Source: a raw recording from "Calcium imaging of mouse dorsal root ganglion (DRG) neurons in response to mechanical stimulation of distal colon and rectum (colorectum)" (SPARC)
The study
The authors keep ganglia connected to the colorectum ex vivo and image sensory neurons while the colorectum is distended, sheared by fluid flow or exposed to chemicals, to characterise colorectal afferents and map them across ganglia.

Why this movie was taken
It is one of many recordings collected across animals, spinal levels and stimuli, and was not chosen for what it shows. It films the L1 ganglion of mouse 20200515 (male, 23.8 weeks, saline group). The stimulus, read from the file name, is mucosal shear (20-30 ml/min in the record); onset times are not recorded. VGLUT2 neurons express GCaMP6f (brighter when calcium rises); only a small share serve the colon. Top: widefield fluorescence, reduced in size. Bottom: same field, aligned, each spot's rise over baseline relative to its surroundings (black none, white 4%), lightly smoothed in space and time; it hides field-wide changes, and movement, focus shifts or debris can light it up. 175 frames, 0 to 34.8 s, one in 12 kept, so brief events can be missed. No scale; the record's pixel size and frame rate do not fit this file.

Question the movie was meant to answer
Do any neurons in this ganglion change their calcium signal during the recording, and if so where and when?

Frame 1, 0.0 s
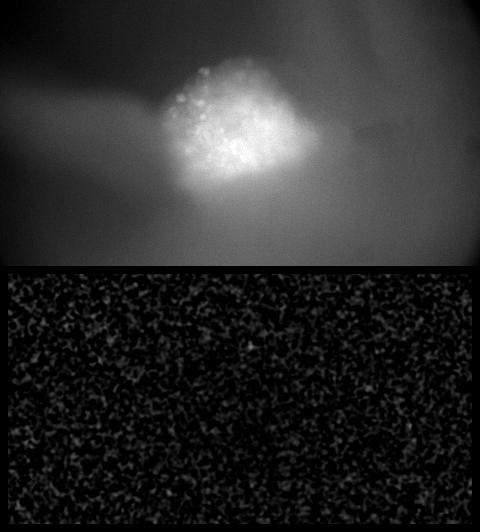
The L1 dorsal root ganglion houses the cell bodies of sensory neurons, each sending one branch to peripheral tissue and another into the spinal cord. The bright, tapering mass is the ganglion, crowded with VGLUT2 neurons expressing GCaMP6f. Round somata stand out singly along one shoulder, while elsewhere stacked, out-of-focus cells merge into a glow. The dim band leaving the opposite, blunter side from the tapered tip is probably nerve or root.

Only a small share of these neurons supply the colon. When flow shears the mucosa, mechanically gated channels in sensitive endings should depolarise them. Spikes then travel to the ganglion and can invade the soma, where voltage-gated calcium channels open and GCaMP6f brightens. The expected response is therefore a few scattered somata rather than the whole ganglion; whether flow is on yet is unknown.

Most of the ganglion looks quiet. Steady brightness reflects indicator amount and resting calcium as well as cell overlap, so the bright somata are not necessarily firing. One neuron near the ganglion's domed edge is probably already raised, its soma about 3% above its resting level although the rise-over-baseline map shows it only as a faint spot. It could be spontaneously active or already driven; one frame cannot say which.

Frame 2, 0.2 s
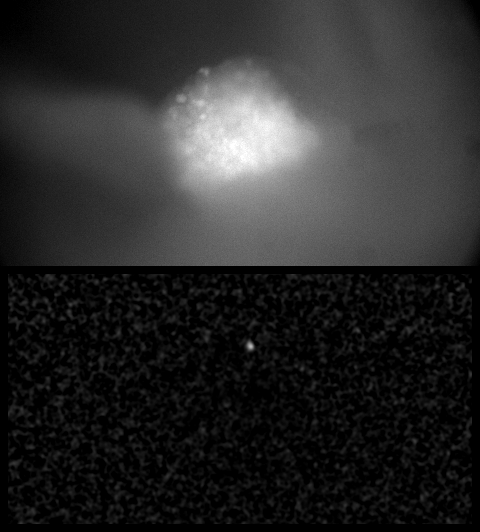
One neuron near the domed edge of the ganglion is active, raising its calcium while its neighbours stay quiet. The faint spot noted at the start has persisted in the same place and grown within 0.2 s into a compact, soma-sized signal, now perhaps 3% above baseline and well clear of the noise. That makes chance flicker unlikely. A focus shift or tissue movement should also have lit other cells or the ganglion's edges, and it has not.

The rise fits spikes opening voltage-gated calcium channels in the soma, with GCaMP6f binding the incoming calcium. Because the soma was already bright in the first frame, the response began at or before the start of the recording, and its true onset is not seen. The rise looks small partly because out-of-focus glow from stacked cells dilutes it, so the spike count cannot be read from it.

Whether shear drove this cell or it fired spontaneously remains open, as does whether it supplies the colon.

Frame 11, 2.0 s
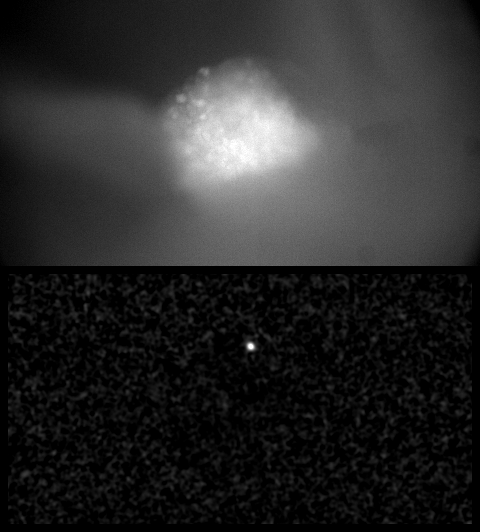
The same neuron near the domed edge keeps accumulating calcium, and it remains the only clear responder. Its signal reaches the map's 4% ceiling by roughly 1 s, but the fluorescence of the soma itself goes on climbing, from about 3% at the start to nearly 7% by 2.0 s, so this is a continuing rise and not a plateau. The spot holds its place and becomes rounder, as one soma would, while no ganglion edge stands out from the noise. That strengthens the case for a real neuronal response over movement.

A climb lasting this long suits a train of spikes, each adding calcium before the soma has pumped out the last, better than one spike. In colorectal DRG preparations GCaMP6f separates single spikes arriving at up to about 4 per second and summates above that [PMC6513768], so a steady build-up suggests faster firing, although slow calcium clearance or release from internal stores could also prolong the signal. Shear remains an unproven trigger.

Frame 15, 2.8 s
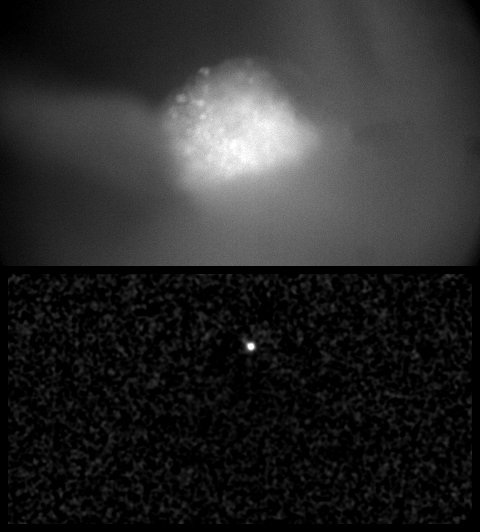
The active neuron near the domed edge is still gaining calcium, and it remains the only clear responder. Its signal stays at the map's ceiling, but the fluorescence of its soma goes on rising from nearly 7% at 2.0 s to almost 8% at 2.8 s, while its centre does not move. The climb is slowing compared with the first second.

Calcium entry therefore still slightly outpaces removal by pumps and mitochondria, which suits continued spiking, though release from stores could contribute. A single early burst followed by decay fits less well.

The faint fringe on one side of the soma is no stronger than the noise, so it is not evidence that a neighbour or the cell's own axon has joined in. Such isolation suits a sparse afferent response, but equally one spontaneously active neuron.

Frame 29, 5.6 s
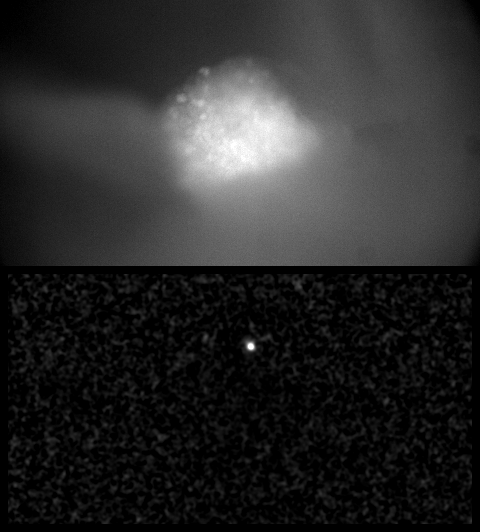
The neuron near the domed edge is now holding its calcium high rather than still gaining it. The fluorescence of its soma peaks at about 8% near 3.2 to 3.4 s and then sags only slightly, to about 7.5% by 5.6 s. Calcium entry and removal are therefore near balance, as maintained firing would produce, although prolonged store release could do the same. Several seconds with so little decay make a lone spike or brief early burst unlikely.

A second cell on the shoulder, where somata stand out singly, may carry slightly raised calcium. A faint rise of roughly 1% has been present at one bright soma since the start and reaches its strongest, nearly 2%, at about 4 to 5 s. Its persistence argues against pure noise, but a bright soma's edge could produce it through a slight shift in position or focus, so I would not yet call it a response. The rest of the ganglion shows no distinct local rise.

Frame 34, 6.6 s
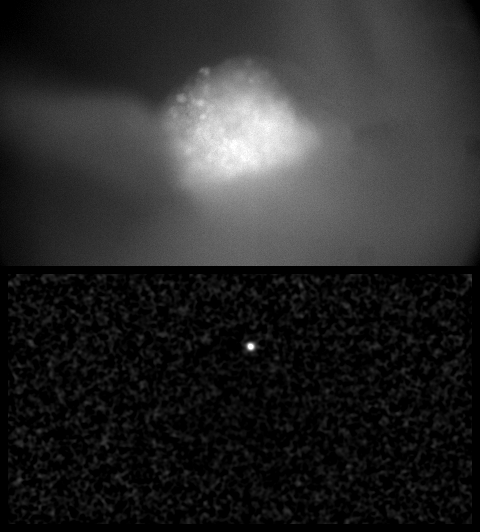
The neuron near the domed edge keeps its calcium high, and an interior neuron toward the ganglion's blunt side probably fires a very brief burst. The domed-edge cell remains at the map's ceiling, but the fluorescence of its soma eases from about 7.5% at 5.6 s to between 6.5 and 7% at 6.6 s, so removal is starting to edge ahead of entry. Continued firing still explains the long elevation most simply, with slow clearance or store release as alternatives.

The interior signal is soma-sized, appears at 5.8 s, reaches a little over 1% at 6.0 to 6.2 s and is gone by 6.6 s. It stands several times above the noise at that place. A few spikes would give such a small, short calcium load.

The possible second cell on the shoulder weakens in the map but lingers at about 1%. It neither builds nor ends, so it stays doubtful.

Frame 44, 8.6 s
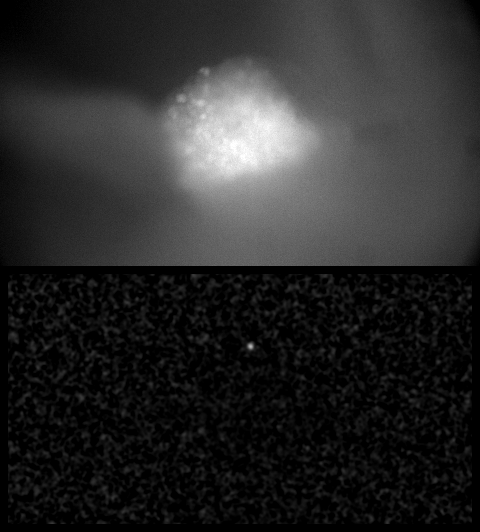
The neuron near the domed edge is now clearing its calcium faster than calcium enters. The fluorescence of its soma eases from about 6.5% at 6.8 s to 6.4% at 7.4 s and then drops steeply, halving to about 3.3% by 8.6 s. Its position holds steady, so a real fall in calcium is likelier than drift out of focus.

The simplest cause is that firing slowed over several seconds and then largely stopped at about 7.5 s, leaving membrane pumps, exchangers and internal stores to remove calcium while GCaMP6f releases what it had bound. A fall by half in little over a second is compatible with clearance after firing ends, though tapering spikes could be slowing it. Adaptation to continuing shear, flow ending or the close of a spontaneous burst would look alike.

No other neuron rises clearly above the noise, so the response remains essentially confined to one cell.

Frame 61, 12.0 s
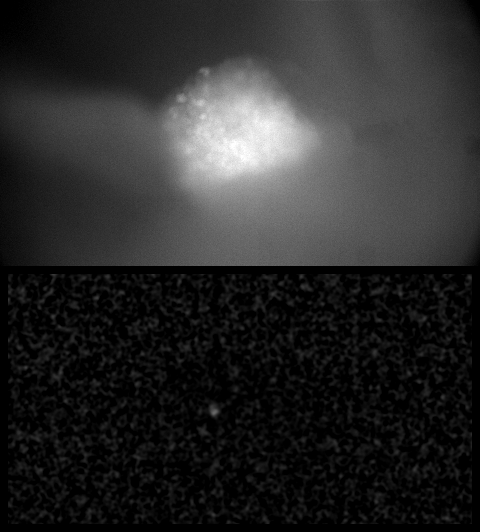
Two interior neurons become active as the first returns to rest. The domed-edge neuron's signal falls to about 2% at 9.8 s and 1% at 10.8 s; a small shoulder of about 1.2% at 11.2 to 11.4 s, on top of a tail still present at 12.0 s, could be a few extra spikes. Pumps and stores have cleared most of the calcium load over a few seconds.

The cell toward the blunt side, at the same place as the brief signal at 6.0 s, rises to a little over 1% at about 8.8 s, with a weaker rise at a deeper interior site, and both sink. By 10.8 s both are up again at roughly 1 to 2%. The one nearer the blunt side peaks near 11.0 s and then falls to under 1%, as a brief burst would, while the deeper one strengthens to nearly 2% by 12.0 s, suggesting further spiking. Overlying glow probably dilutes both.

Their two near-simultaneous onsets could reflect a shared stimulus, coupling or coincidence. The ganglion does not move measurably and its edges stay unlit, so a tissue shift is a poor explanation. Shear remains unproven as the trigger.

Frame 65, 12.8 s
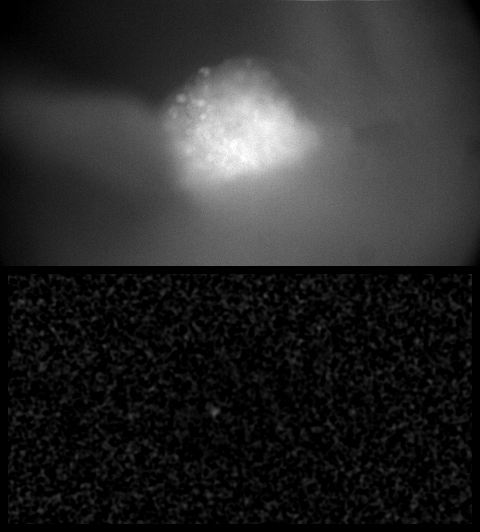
The deeper interior neuron has probably stopped gaining calcium and is beginning to clear it. Its signal holds near 2% through about 12.4 s, then slips to roughly 1.5% by 12.8 s without moving, so calcium removal now seems to outpace entry. The drop is only modestly larger than the flicker between frames, so this is a likely turning point rather than an established decay.

If the fall continues, this neuron will have been active for only a few seconds, against about twelve for the domed-edge cell, whose tail has now sunk to the noise. That would suit a shorter spike train, though depth and overlying glow make its small amplitude a poor guide to spike number.

Its neighbour toward the blunt side stays under 1%, at most a weak residue of its last burst. With no new cell joining, activity remains sparse, and nothing here separates a shear response from spontaneous firing.

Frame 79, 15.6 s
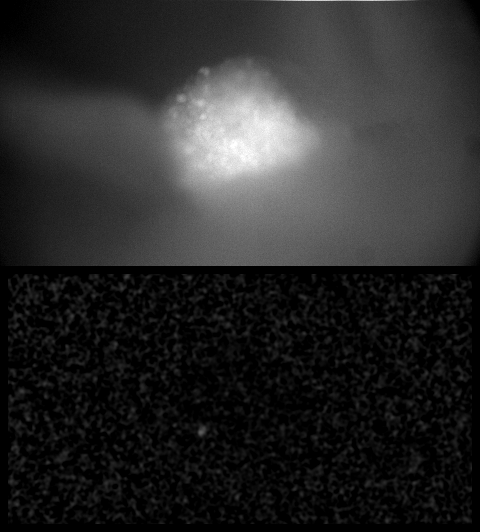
The interior neuron toward the blunt side becomes active again as the deeper one returns to rest. The deeper neuron's signal fades from about 1.2% at 13.2 s to about 0.6% by 14.4 s, supporting the turning point suggested at 12.8 s: calcium clearance has overtaken entry, probably because spiking stopped.

The active cell lies about three soma widths away, nearer the blunt side. Its signal grows from about 14 s and builds in place to nearly 2% by 15.6 s, as accumulating calcium from several spikes would. It occupies the same spot as the brief signals at 6.0, 8.8 and 11.0 s, so this is almost certainly one neuron firing in repeated bouts.

One cell rising as another falls could reflect staggered afferent responses, independent spontaneous firing or, less directly, the chemical cross-excitation described in DRGs [PMC4549732]. The fixed separate positions argue against a signal spreading between them, and shear remains unproven.

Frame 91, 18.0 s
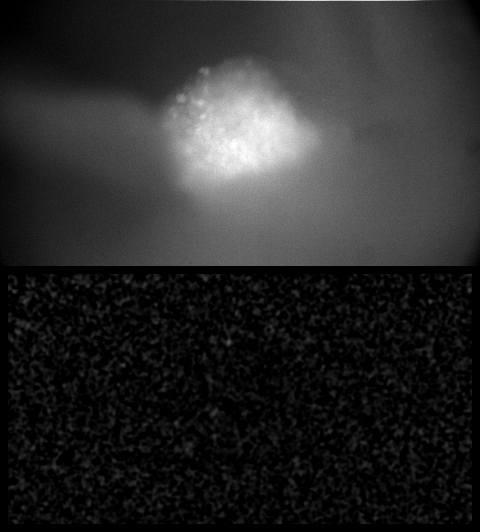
The interior neuron toward the blunt side returns to near rest after a few seconds. Its signal slips from nearly 2% at 15.6 s to little over 1% by 16.8 s, rises slightly at 17.2 to 17.4 s and is close to the noise by 18.0 s, all without moving. Calcium removal has therefore overtaken entry, probably because spiking slowed and stopped; the small late rise could be a few last spikes.

The deeper interior neuron fires again, briefly. A rise of about 1% returns at exactly its earlier position at 17.4 to 17.8 s and is fading by 18.0 s.

A new neuron near the domed edge begins to stir. Its signal appears at about 17.0 s, at a little over 1%, dips and is back at the same level at 18.0 s. It lies about three soma widths along the dome from the first responder, toward the shoulder, so it is a different cell; the first responder's own site stays dark.

Repeated activity in the same interior cells suits intermittent bursting, whether spontaneous or shear-driven.

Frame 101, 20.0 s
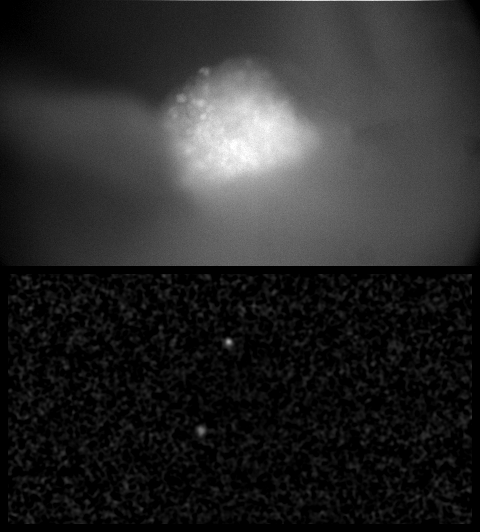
Two neurons are loading calcium together, one near the domed edge and one toward the blunt side. The faint signal near the domed edge at 18.0 s has become a real response: it climbs in place, with a brief pause around 19.0 s, to roughly 3% by 20.0 s. This is a second dome neuron, not the first responder firing again, for it sits about three soma widths from that cell, whose site remains at rest. The gradual climb fits spikes adding calcium faster than pumps remove it.

The interior neuron toward the blunt side emerges at about 19.2 to 19.4 s and reaches roughly 2% by 20.0 s. It holds the position of the cell active at 6.0, 8.8, 11.0 and 14 to 17.6 s, so that neuron has resumed firing. The deeper interior neuron's brief activity has faded.

The offset onsets and the unlit ganglion edge argue against movement. Repeated bouts in the blunt-side cell strengthen the case for intermittent bursting, but fluctuating shear could also produce them.

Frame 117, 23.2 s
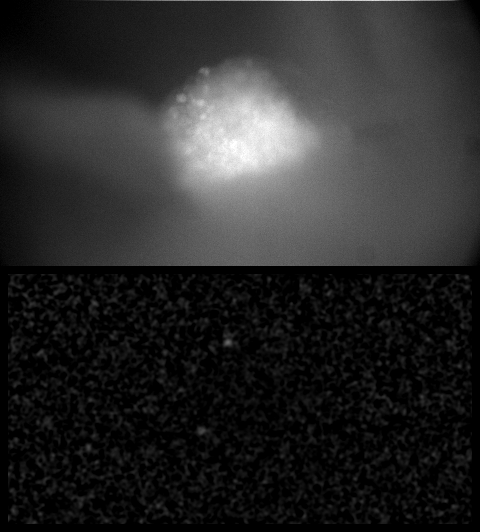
Two neurons refill with calcium and then begin clearing it, on closely matching schedules. The cell near the domed edge slips from about 3% to a little over 2% by 20.6 s, climbs to near the map's ceiling by 21.6 s, then falls to roughly 1.5% by 23.2 s. The one toward the blunt side dips to about 1.5% by 21.0 s, peaks near 3% at 22.2 s and drops to little over 1%. Each holds its place. A renewed burst of spikes would explain the second climb, and its end would let pumps and stores lower calcium.

The parallel rise and fall favours a shared influence, such as uneven shear reaching two afferents or cross-excitation, over the independent bursting I leaned toward at 20.0 s. A slight focus shift could also dim both cells together, though their peaks differ in time and no other soma lights up. One shared cycle could still be coincidence, and no stimulus timing links it to shear.

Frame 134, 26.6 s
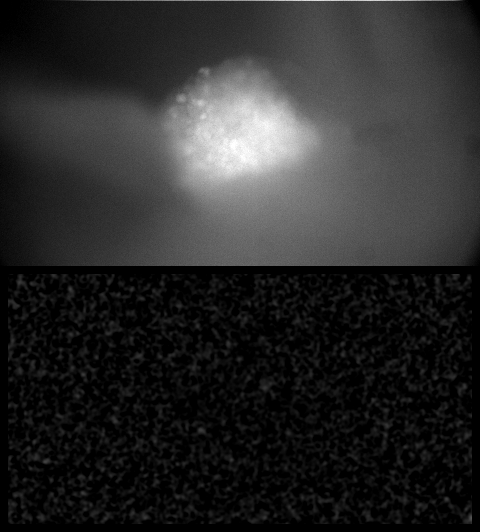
The second dome neuron fires another probable burst and then nears rest, this time without its partner toward the blunt side. Its signal climbs unevenly in place, with a small step at about 24.0 s, to a peak at 25.0 to 25.2 s about as high as its last one, as renewed spiking would produce if calcium entered before the last load had cleared. It then drops to about 1.3% by 26.0 s and under 1% by 26.6 s. It loses half its signal in roughly half a second, so firing probably ends abruptly and pumps and stores clear a modest load quickly.

The partner instead fades, lingering just under 1% to about 24.6 s and reaching noise level by 25.2 s. At 26.4 to 26.6 s a small, soma-sized rise of nearly 1% returns at its site, probably the start of another weak burst. This divergence weakens the shared influence I favoured at 23.2 s, although a common stimulus could still drive afferents with different thresholds or adaptation. Intermittent, largely independent bursting is again at least as plausible, with shear still unproven.

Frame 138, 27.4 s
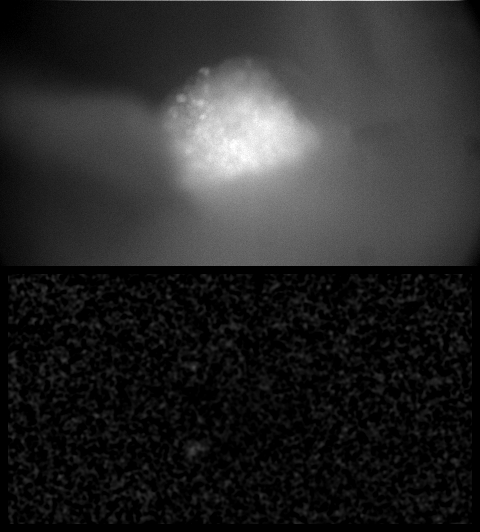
A new signal appears at the ganglion's margin while the interior cell toward the blunt side finishes a brief, weak burst. A patch emerges at the blunt side's corner, across from the shoulder of distinct somata, at about 27.0 to 27.2 s and reaches roughly 1.5% by 27.4 s. It is broader and less compact than the earlier somatic signals and lies close to the ganglion's edge, so calcium in one or more out-of-focus neurons and a small local movement both need considering. Against a general shift, the rest of the ganglion does not move and no other stretch of its edge lights up.

A fainter spot of about 1% over a bright shoulder soma is visible too, but it has been building slowly since about 19 s and so did not begin with the patch.

The blunt-side interior neuron peaks at about 1% at 26.8 s and is gone by 27.4 s, a small load quickly cleared. A diffuse signal under 1% toward the tapered tip, present since about 26 s, persists; it could be a weakly active neuron deep below focus.

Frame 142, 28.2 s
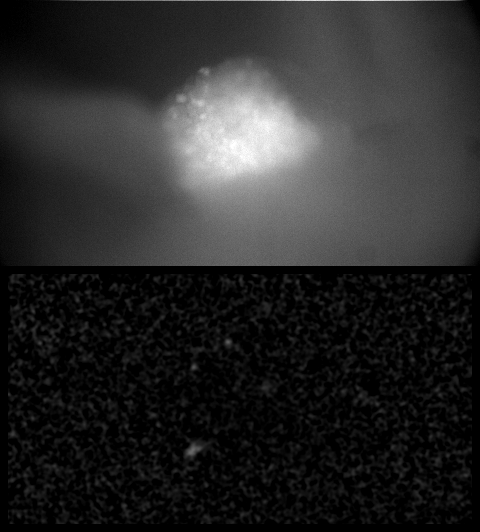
Calcium entry in one or more neurons at the ganglion's corner now explains the marginal patch better than tissue movement does, though movement confined to that corner is not excluded. The patch keeps its place and strengthens to roughly 2% by 27.8 s, then levels off, lengthening slightly along the margin. The shoulder, dome and tip of the ganglion stay still, and the equally sharp edge elsewhere does not brighten. Two adjoining active cells, a soma blurred by depth or a calcium-loaded process could each give this elongated shape.

The small signal over a bright shoulder soma persists at about 1 to 1.5%, but it rose over many seconds before the patch and so does not point to a shared shift.

The second dome neuron begins another, smaller rise. A compact spot returns at its position at about 27.6 to 27.8 s and reaches roughly 1.5% by 28.2 s, as a few more spikes would produce. The first responder's site stays at rest.

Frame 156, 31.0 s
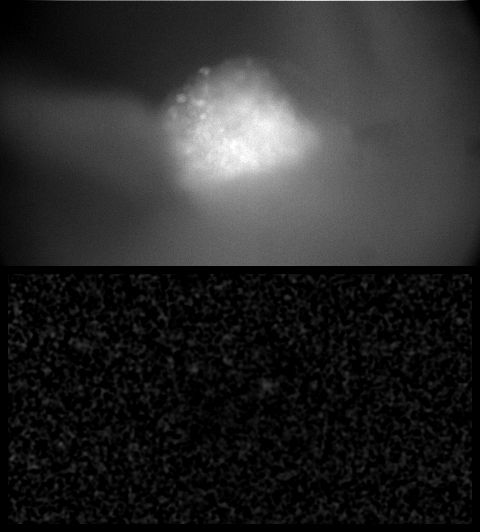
The second dome neuron and the marginal patch return to baseline, leaving the ganglion nearly quiet. The dome neuron peaks at about 1.7% at 28.4 s and is back in the noise by 29.0 s, a short burst quickly cleared. The marginal patch holds near 2% to 28.6 s, weakens to little over 1% by 29.2 s and leaves a faint residue that is lost by about 30.8 s. Its fall over one to two seconds is what cells clearing calcium after a short spike train would show; the ganglion still does not move, so a shift that reversed is less likely.

The shoulder soma does not join this fading: its signal of about 1% flickers in the map but persists. A slow, small change like this could be weakly raised calcium or slow drift at a bright cell's edge.

A diffuse interior signal toward the tapered tip also continues, reaching about 1% by 31.0 s. It has lasted some five seconds, too long for noise, and its breadth suits a weakly active neuron well below focus. No earlier responder has resumed firing by 31.0 s.

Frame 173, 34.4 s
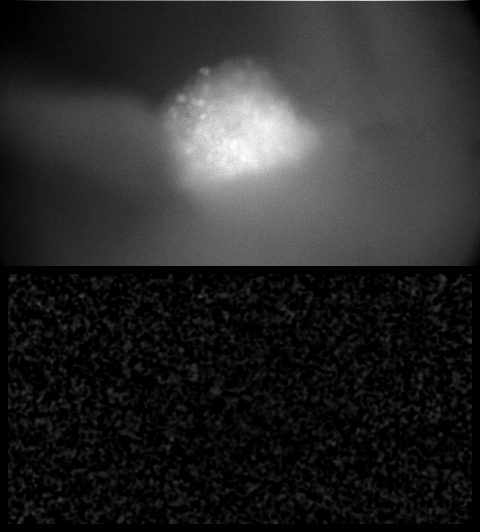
A neuron just inside the shoulder of distinct somata fires two brief probable bursts. A compact, soma-sized spot emerges at about 32.0 s, reaches about 2% at 32.4 to 32.6 s, sinks to under 1% at 33.2 s, returns to about 1.5% in the same place at 33.8 s and is fading by 34.4 s. Short spike trains separated by a pause would produce this, since a small calcium load can clear, and GCaMP6f dim, within about a second.

Movement is an unlikely alternative. The ganglion does not shift measurably, and brightness changes so gently across this site that a displacement of several soma-edge widths would be needed. The nearby bright shoulder soma keeps the faint signal of about 1% it has carried for many seconds and does not follow the compact cell's two peaks, which favours calcium in that cell.

The diffuse deep signal toward the tapered tip fades after about 33 s, and both dome neurons stay quiet. Shear remains unproven as the trigger.

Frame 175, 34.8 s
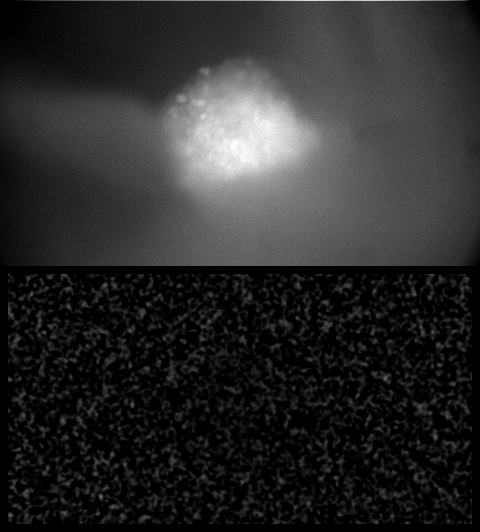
The ganglion ends the recording with no neuron showing a distinct local calcium rise. The last trace of the two probable bursts just inside the shoulder sinks toward the noise by 34.8 s, as expected if spiking has stopped and the cell has cleared a small load. The slightly stronger speckle at 34.8 s covers tissue outside the ganglion too, so it is noise, probably because smoothing in time has fewer frames to average at the end.

Across the recording, two separate neurons near the domed edge give the clearest responses, the first from 0 to about 12 s and the second from about 17 to 29 s. Interior cells respond more weakly, one of them in repeated bouts. Most of the ganglion shows no distinct local rise, which suits sparse activity, although deep or weakly firing cells could be missed. Shear-driven and spontaneous activity remain indistinguishable without flow timing, and nothing here shows that the active cells supply the colon.

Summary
DRG somata report activity at distant endings: spikes reach the cell body, voltage-gated calcium channels open, and GCaMP6f brightens until pumps and stores clear the calcium. Here, one neuron near the ganglion's domed edge does this most clearly. Its calcium is already raised at 0.0 s, peaks at about 8% near 3.2 to 3.4 s, sags slowly to 7.4 s, halves in little over a second and reaches rest by about 12.5 s. Maintained firing that slows and then stops is the simplest explanation, but spikes were not recorded.

A second neuron, about three soma widths along the dome, is active from about 17 to 29 s in uneven bouts, with peaks near 4% at 21.8 and 25.2 s and a last small one at 28.4 s. In the crowded interior, one neuron toward the blunt side fires in repeated bouts: briefly at 6.0, 8.8 and 11.0 s, then from about 14 to 17.6 s and 19.2 to 24.8 s (peak 3% at 22.0 s), and weakly at 26.8 s. A deeper one is active weakly at about 9 s, then from 10.6 to 14 s, and again at 17.6 s. A marginal patch at 27.0 to 29.6 s is more likely calcium in out-of-focus cells than movement. A cell inside the shoulder fires twice, at 32.0 to 34.4 s, and no distinct rise remains at 34.8 s.

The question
Yes: at least five neurons at separate, fixed places change their calcium signal. They are the first dome cell (saturated in the map at 6.6 s), the second dome cell (20.0 to 26.0 s), the blunt-side interior cell (15.6 and 22.0 s), the deeper interior cell (12.0 s) and the cell inside the shoulder (32.4 and 33.8 s). The patch at the blunt corner (27.4 to 28.8 s) is probably neuronal too: the ganglion does not move and its edge elsewhere does not brighten, and a patch of the same shape appears at the same place in two recordings of this ganglion named as distension. Slow signals of about 1% over shoulder somata and toward the tapered tip remain doubtful. The map cannot exclude field-wide changes or weak, deep cells. With no flow timing, the movie cannot show whether shear drove any response or whether these cells supply the colon.

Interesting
The two dome neurons take turns: one shows a single elevation of about twelve seconds, and the other stays at rest until about 17 s and then fires in uneven bouts. They could be afferents with different thresholds and adaptation to the same flow, or unrelated spontaneous cells. I am confident they are two cells, but not of the cause. Timed flow steps with no-flow controls would test this.

Both dome neurons' sites stay silent in the two recordings of this ganglion named as distension, whereas the deeper interior site rises to about 7% in one of them. In pelvic-nerve afferents, mucosal units answer shear but not distension, and muscular-mucosal units answer both [PMC6513768]. The dome cells could be of the first kind and the deeper cell of the second, but this is a guess from single trials without stimulus times. Repeating both stimuli with recorded onsets would test it.

The second dome neuron and the blunt-side cell rise and fall nearly together at 19 to 24 s (correlation about 0.9), then diverge; the blunt-side and deeper cells also rise together near 9 and 11 s. This could mean shared input, cross-excitation, which is described in sensory ganglia [PMC4549732], or coincidence; my confidence in a link is low. Repeated trials, cross-correlation, and blocking purinergic receptors or gap junctions would separate these.

The first dome neuron is already active as the recording opens. Flow may have just begun, or excitation light or spontaneous firing may be responsible. A pre-stimulus baseline and recordings with light but no flow would test it.

